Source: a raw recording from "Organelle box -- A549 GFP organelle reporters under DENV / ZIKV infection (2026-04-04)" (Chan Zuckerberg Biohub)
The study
Live A549 human lung adenocarcinoma cells, each well carrying one GFP-tagged organelle marker, were filmed on a spinning-disk confocal uninfected, or after Dengue or Zika virus was added, usually one well per condition.

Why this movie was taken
It is one of many fields in a survey of organelles under infection, not chosen for what it shows; it may be uneventful. This is the Zika well, D3. Left panel: GFP-tagged EDC4, a P-body marker, as a maximum projection that may not span the whole cell depth, reduced in size, gamma 0.7; the brightest parts can saturate. Right panel: label-free phase of the same field, one plane. Scale 0.352 µm per pixel. Five frames, at 0, 6, 12, 18 and 24 h after the first; filming began a few hours after virus was added (exact delay and dose not given). No channel reports which cells are infected. Cells can move, divide or detach unseen between frames. Bleaching, drift and focus are uncorrected. Other Zika fields, uninfected (D1) and Dengue (D2) movies share the layout and fixed contrast; fields of one well may overlap and are not independent replicates.

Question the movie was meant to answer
Do the distribution and brightness of the EDC4 reporter, or the cells' number and shape, change over 24 h in the Zika well, and does any change differ from the uninfected and Dengue wells?

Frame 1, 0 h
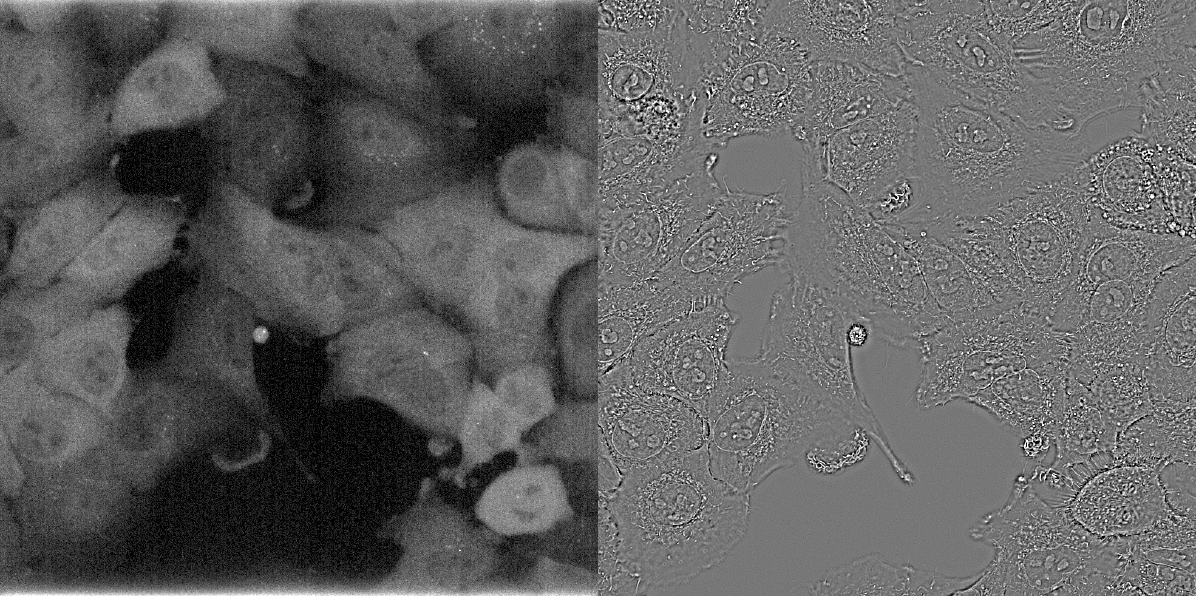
These A549 lung carcinoma cells keep most of their EDC4 dispersed at this point, with only a little gathered into P-bodies. EDC4 is a scaffold that joins the decapping enzyme DCP2 to its activator DCP1. Once an mRNA loses its cap, the exonuclease XRN1 can degrade it, and P-bodies form where these proteins condense with untranslated RNA.

Zika replicates in the cytoplasm on remodelled ER. In other work, flavivirus RNA stalls XRN1, and P-bodies are disrupted in several flavivirus infections or lose components to replication sites (PMC3939463). This movie asks whether EDC4 redistributes or the cells deteriorate.

Already a few hours after virus addition, EDC4-GFP is mostly a haze, with small puncta in only some cells, such as the cluster in a cell at the upper right edge. Signal also overlies the nuclei, with darker nucleoli, though a projection may add cytoplasm from above or below. Cells differ in brightness, probably through expression and thickness, since some of the brightest are compact.

Most cells are flat and spread, with intact nuclei, in a sheet broken by bare gaps. A small rounded body with a long thin tail and several granular bodies may be retracting cells or fragments. Uninfected fields at the same time show the same haze with sparse puncta, so this starting pattern is not evidence of Zika.

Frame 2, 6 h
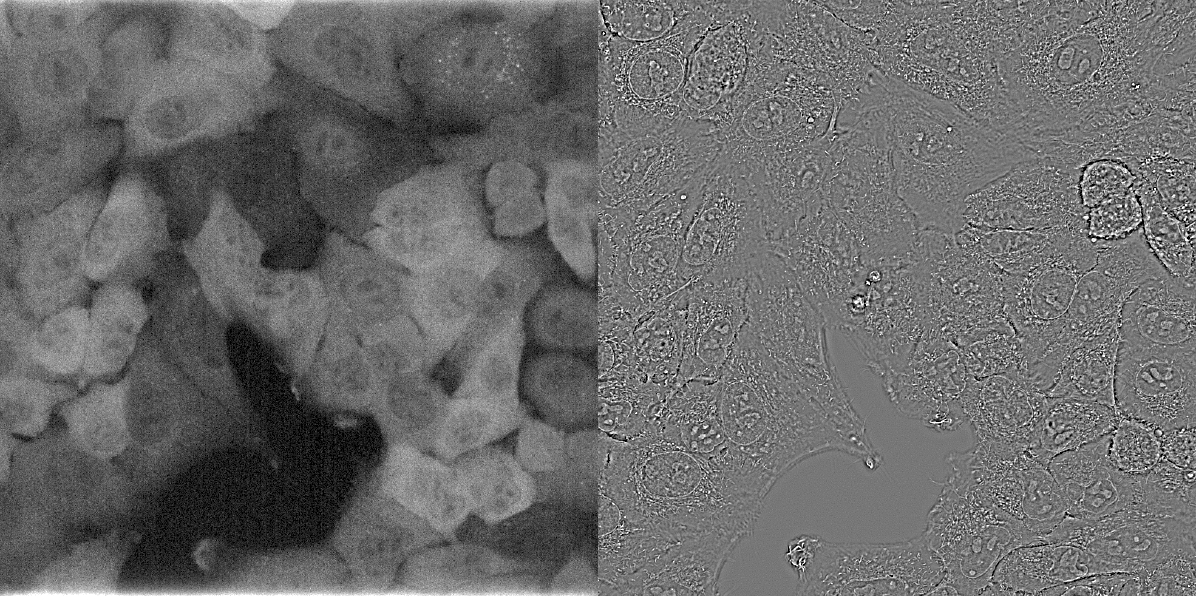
The A549 sheet is still behaving like a healthy, growing epithelial culture: cells are spreading into open space and probably dividing, with no clear sign of Zika damage. The two smaller gaps on the left have filled, the large one has narrowed, so that bare ground falls from about 15% to 6% of the field, and the field holds more and smaller cells. Uninfected and Dengue fields are closing their gaps too. A compact, rounded doublet at the upper right, and similar bright pairs to the left and lower right, look like recent daughters, though no mitosis was caught and cells may also have migrated in. Their brightness probably reflects thickness as much as extra EDC4.

EDC4 remains mainly diffuse. The upper-right punctate cell, recognisable by its two large nucleoli, has moved about 15 to 20 µm further into view, so its puncta can now be seen all around the nucleus and are densest on one side. They are no brighter than before, so its P-bodies persist, but growth in number cannot be claimed because part of the cell was hidden at 0 h. A bright speck in a central cell at 0 h is no longer apparent there. P-bodies are therefore neither lost nor induced across the field. Infection may be too early or too rare to show.

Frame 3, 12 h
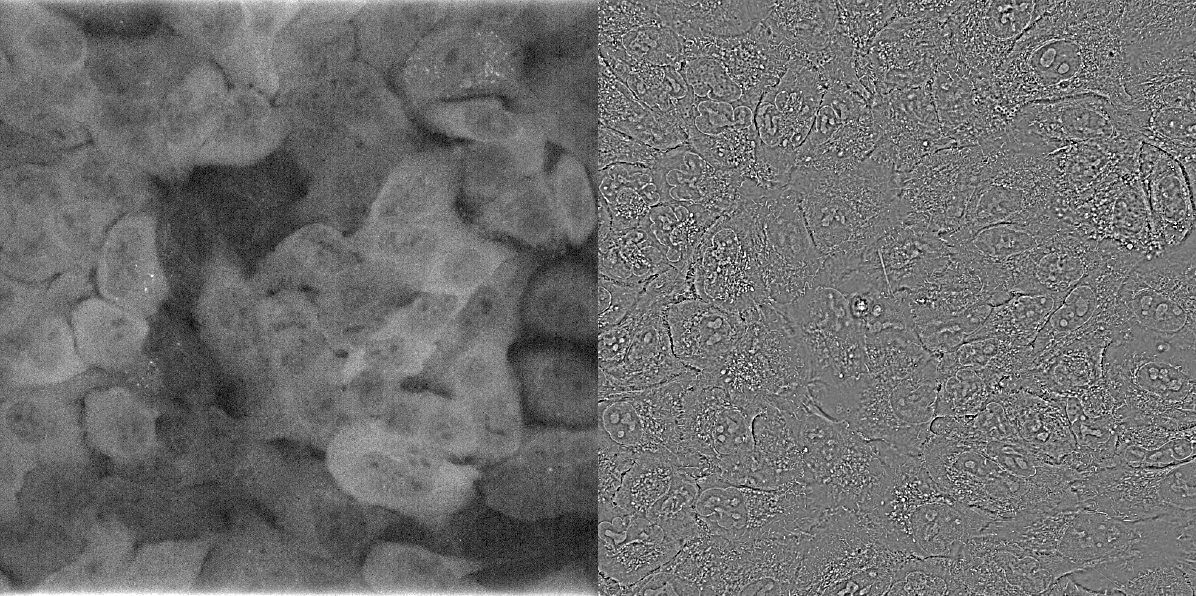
The A549 cells have closed the large gap, so this sheet is still spreading and adhering rather than shedding cells. Phase now shows cell bodies and nuclei across the formerly bare area. The EDC4-GFP there is dim, probably because the cells are stretched thin or express little. Migration from the margins, with some division, would explain the closure. The upper-right rounded doublet has also flattened into the sheet, as expected of daughters respreading after mitosis rather than dying cells.

The main new change is in nuclear shape. About ten nuclei, mostly in the left half, are now lobed or deeply notched, several of them folded around a granular perinuclear mass, whereas nuclei there were mostly smooth ovals at 6 h. In other work Zika replication vesicles gather on one side of the nucleus in A549 cells, at the microtubule-organizing centre (PMC13288479), so a replication site pressing on the nucleus is a reasonable guess. Uninfected fields show mostly smooth nuclei with only an occasional notch, even once confluent at 24 h, which makes crowding alone less likely. Without a viral marker, infection remains unproven.

EDC4 stays mostly diffuse. The upper-right cell keeps its puncta, still densest on the same side of the nucleus as at 6 h, and a few bright puncta have appeared in and beside a cell at left. P-bodies are therefore persisting or forming in a minority of cells, perhaps through local mRNA repression or stress; movement into focus could also contribute.

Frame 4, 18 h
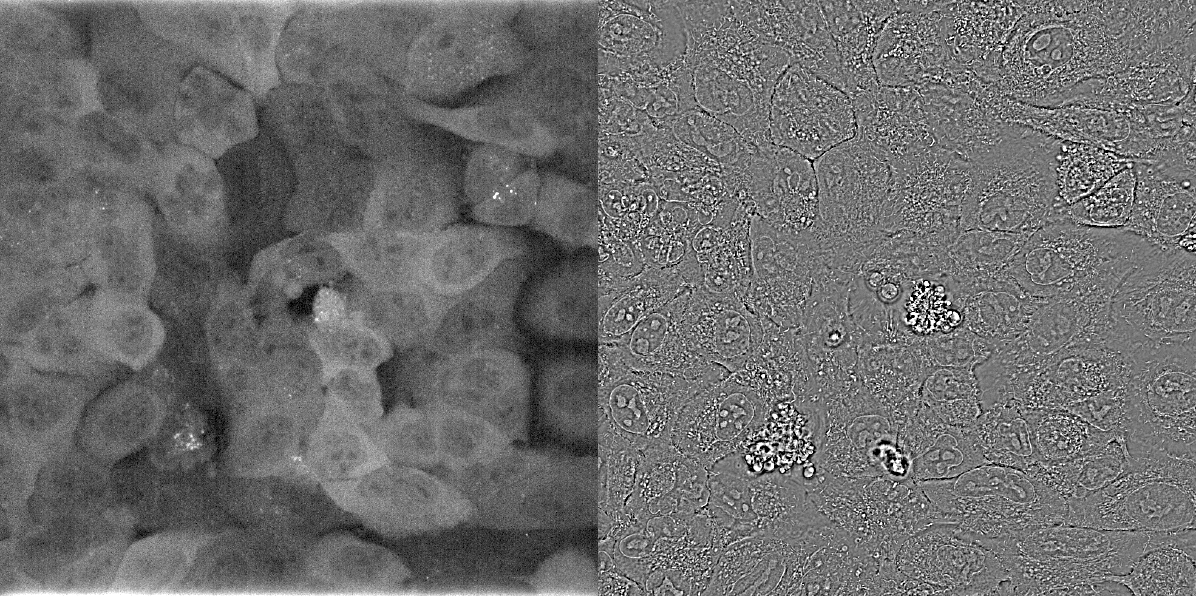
A few A549 cells are now probably dying, while most of the sheet stays attached and spread. Two clusters of tightly packed, refractile blebs and a smaller dense body have appeared since 12 h, resembling apoptotic cells breaking up. The central cluster coincides with a compact, bright, grainy EDC4-GFP body beside a small dark gap, consistent with a cell shrinking and pulling away. Drifting remnants settling on the sheet could look similar. Zika kills A549 cells mostly late: in one study no apoptosis was detectable 24 h after infection and mortality appeared at 48 h (PMC6912272). Deaths this early could be the first infected cells to fail or ordinary loss; two uninfected fields that stayed in focus show no comparable blebbed clusters within their sheets at 18 h, but a Dengue field already had blebbing cells at 12 h.

Bright GFP grains over the lower-left cluster and beside the small dense body should not be counted as P-bodies: collapsed cytoplasm or autofluorescent debris may produce them. At the right, several bright puncta lie along the shared border of two compact, granular cells whose outlines are still intact; these are better P-body candidates, perhaps reflecting stress. The upper-right cell's puncta are fewer and fainter, through partial dissolution or focus. Some nuclei at left remain lobed. EDC4 elsewhere remains diffuse, so there is no field-wide P-body response.

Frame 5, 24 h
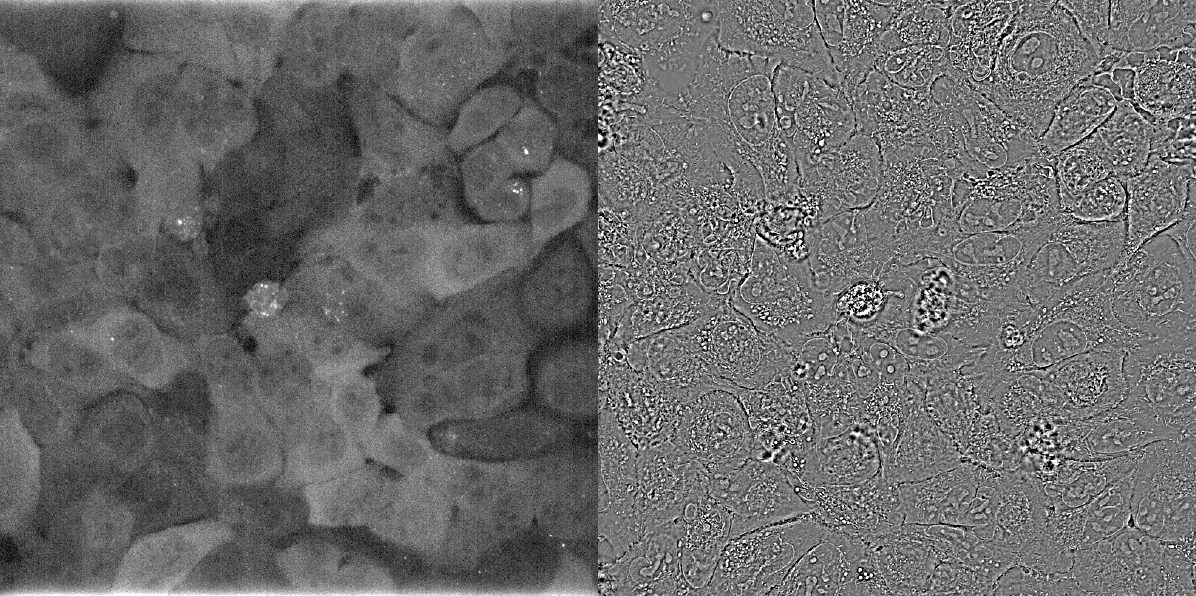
Cell death continues and has spread to more sites, while the A549 sheet around it stays crowded and attached. Two more compact, grainy EDC4-GFP bodies, left of centre, now match refractile clusters in phase, and another dark, granular cluster lies at the lower right with more at the left and right margins. They are probably newly dying cells, though drifting remnants are possible. The central cluster persists in phase but keeps only scattered GFP grains, so the earlier body probably leaked or degraded its diffuse reporter, or moved. Neighbours have closed the small gap beside it. The lower-left cluster has shrunk and lost its bright grains, through dispersal or perhaps engulfment.

The upper-right punctate cell is still present and undivided, with the same two large nucleoli in one nucleus, but only a few faint puncta remain, so its P-bodies are probably dissolving, unless focus hides them. Below it, where two compact cells shared a border with bright foci at 18 h, two compact cells in a well-outlined group each carry one or a few bright foci. These P-bodies therefore persisted or reformed in that pair.

EDC4 elsewhere remains diffuse. Over 24 h this field shows gap closure, late scattered death and no general gain or loss of P-bodies. Debris is commoner here, and in a second field of this well, than in one Dengue field or two uninfected fields at 24 h, which fits a Zika effect without proving one from single wells.

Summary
EDC4 links the decapping enzyme DCP2 to its activator DCP1. P-bodies form when such proteins condense with untranslated mRNA, so cells can hold EDC4 either dispersed or in puncta. Most A549 cells here kept it dispersed from 0 to 24 h.

One large cell at the upper right, followed by its two big nucleoli, held many small puncta from 0 to 12 h, always clearest at 6 and 12 h when it was fully in view, fewer at 18 h and only a few faint ones at 24 h; it did not divide. Other cells showed puncta later: one at left at 12 h, and a pair of compact, granular cells at right, with bright foci at their border at 18 h and one or a few in each of two compact cells there at 24 h.

The sheet meanwhile behaved like growing epithelium. Cells narrowed the bare gaps by 6 h and covered them by 12 h, through spreading, migration and probably division. At 12 h about ten nuclei had become lobed or notched, many around a granular perinuclear mass. Refractile, blebbed bodies, probably dying cells, numbered three at 18 h and at least five at 24 h, with grainy GFP in several. Neighbours stayed attached. No signal identifies infected cells.

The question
EDC4: no change that sets Zika apart. It stayed mostly diffuse in all five frames, with puncta in a changing minority of cells. Two uninfected fields that stayed in focus and one Dengue field look the same, and the largest, brightest puncta were in a few dim cells of one uninfected and the Dengue field. Typical cell brightness rose to 12 h, then dipped slightly by 24 h, in both Zika fields examined; the uninfected fields did not dip and the Dengue field dipped less. Bleaching, thickness and focus are uncorrected, so I claim no change in expression.

Number and shape: bare ground fell from about 15% to 6% to almost none (0, 6, 12 h), and uninfected and Dengue fields closed their gaps too. What differs is debris and nuclear shape. At 24 h this field had at least five refractile bodies and a second Zika field four, against one in the Dengue field, which also had blebbing cells at 12 h, and none in the two uninfected fields. Lobed nuclei were also commoner here than in the uninfected fields. That fits a Zika effect, but there is one well per condition, and starting density and focus differed between fields, so it does not establish one.

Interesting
1. P-bodies took two forms: many small puncta in a spread cell (6 h), and a few bright foci in compact cells (18 and 24 h). Stress or a different cell-cycle stage could explain this; so could focus. Because these are different cells, it is not one set of P-bodies fusing. I am moderately sure of the contrast, unsure of its cause. Frequent z-stacks with DCP1A and G3BP1 staining would separate P-bodies from stress granules.

2. Nuclei became lobed around granular masses by 12 h, before the debris appeared. In A549 cells Zika replication vesicles cluster on one side of the nucleus (PMC13288479), and could press on it; abnormal division is an alternative. Confluent uninfected fields had few such nuclei, so crowding alone is less likely. Confidence is moderate for the change, low for its cause. Staining for viral envelope or double-stranded RNA with a nuclear dye, against density-matched uninfected cells, would test it.

3. The deaths came early for Zika: in one A549 study apoptosis was undetectable at 24 h after infection and mortality appeared at 48 h (PMC6912272). A higher dose, the extra hours before filming or ordinary loss could explain this. Confidence is low. Caspase-3 and envelope staining of the same cells would show whether the dying cells are the infected ones.

4. The lower-left refractile cluster shrank between 18 and 24 h, and neighbours closed the small central gap. Live A549 cells may engulf remnants and seal the sheet, though debris may simply disperse. Confidence is low for engulfment, moderate for closure. Annexin V, a membrane label and minute-scale imaging would test it.

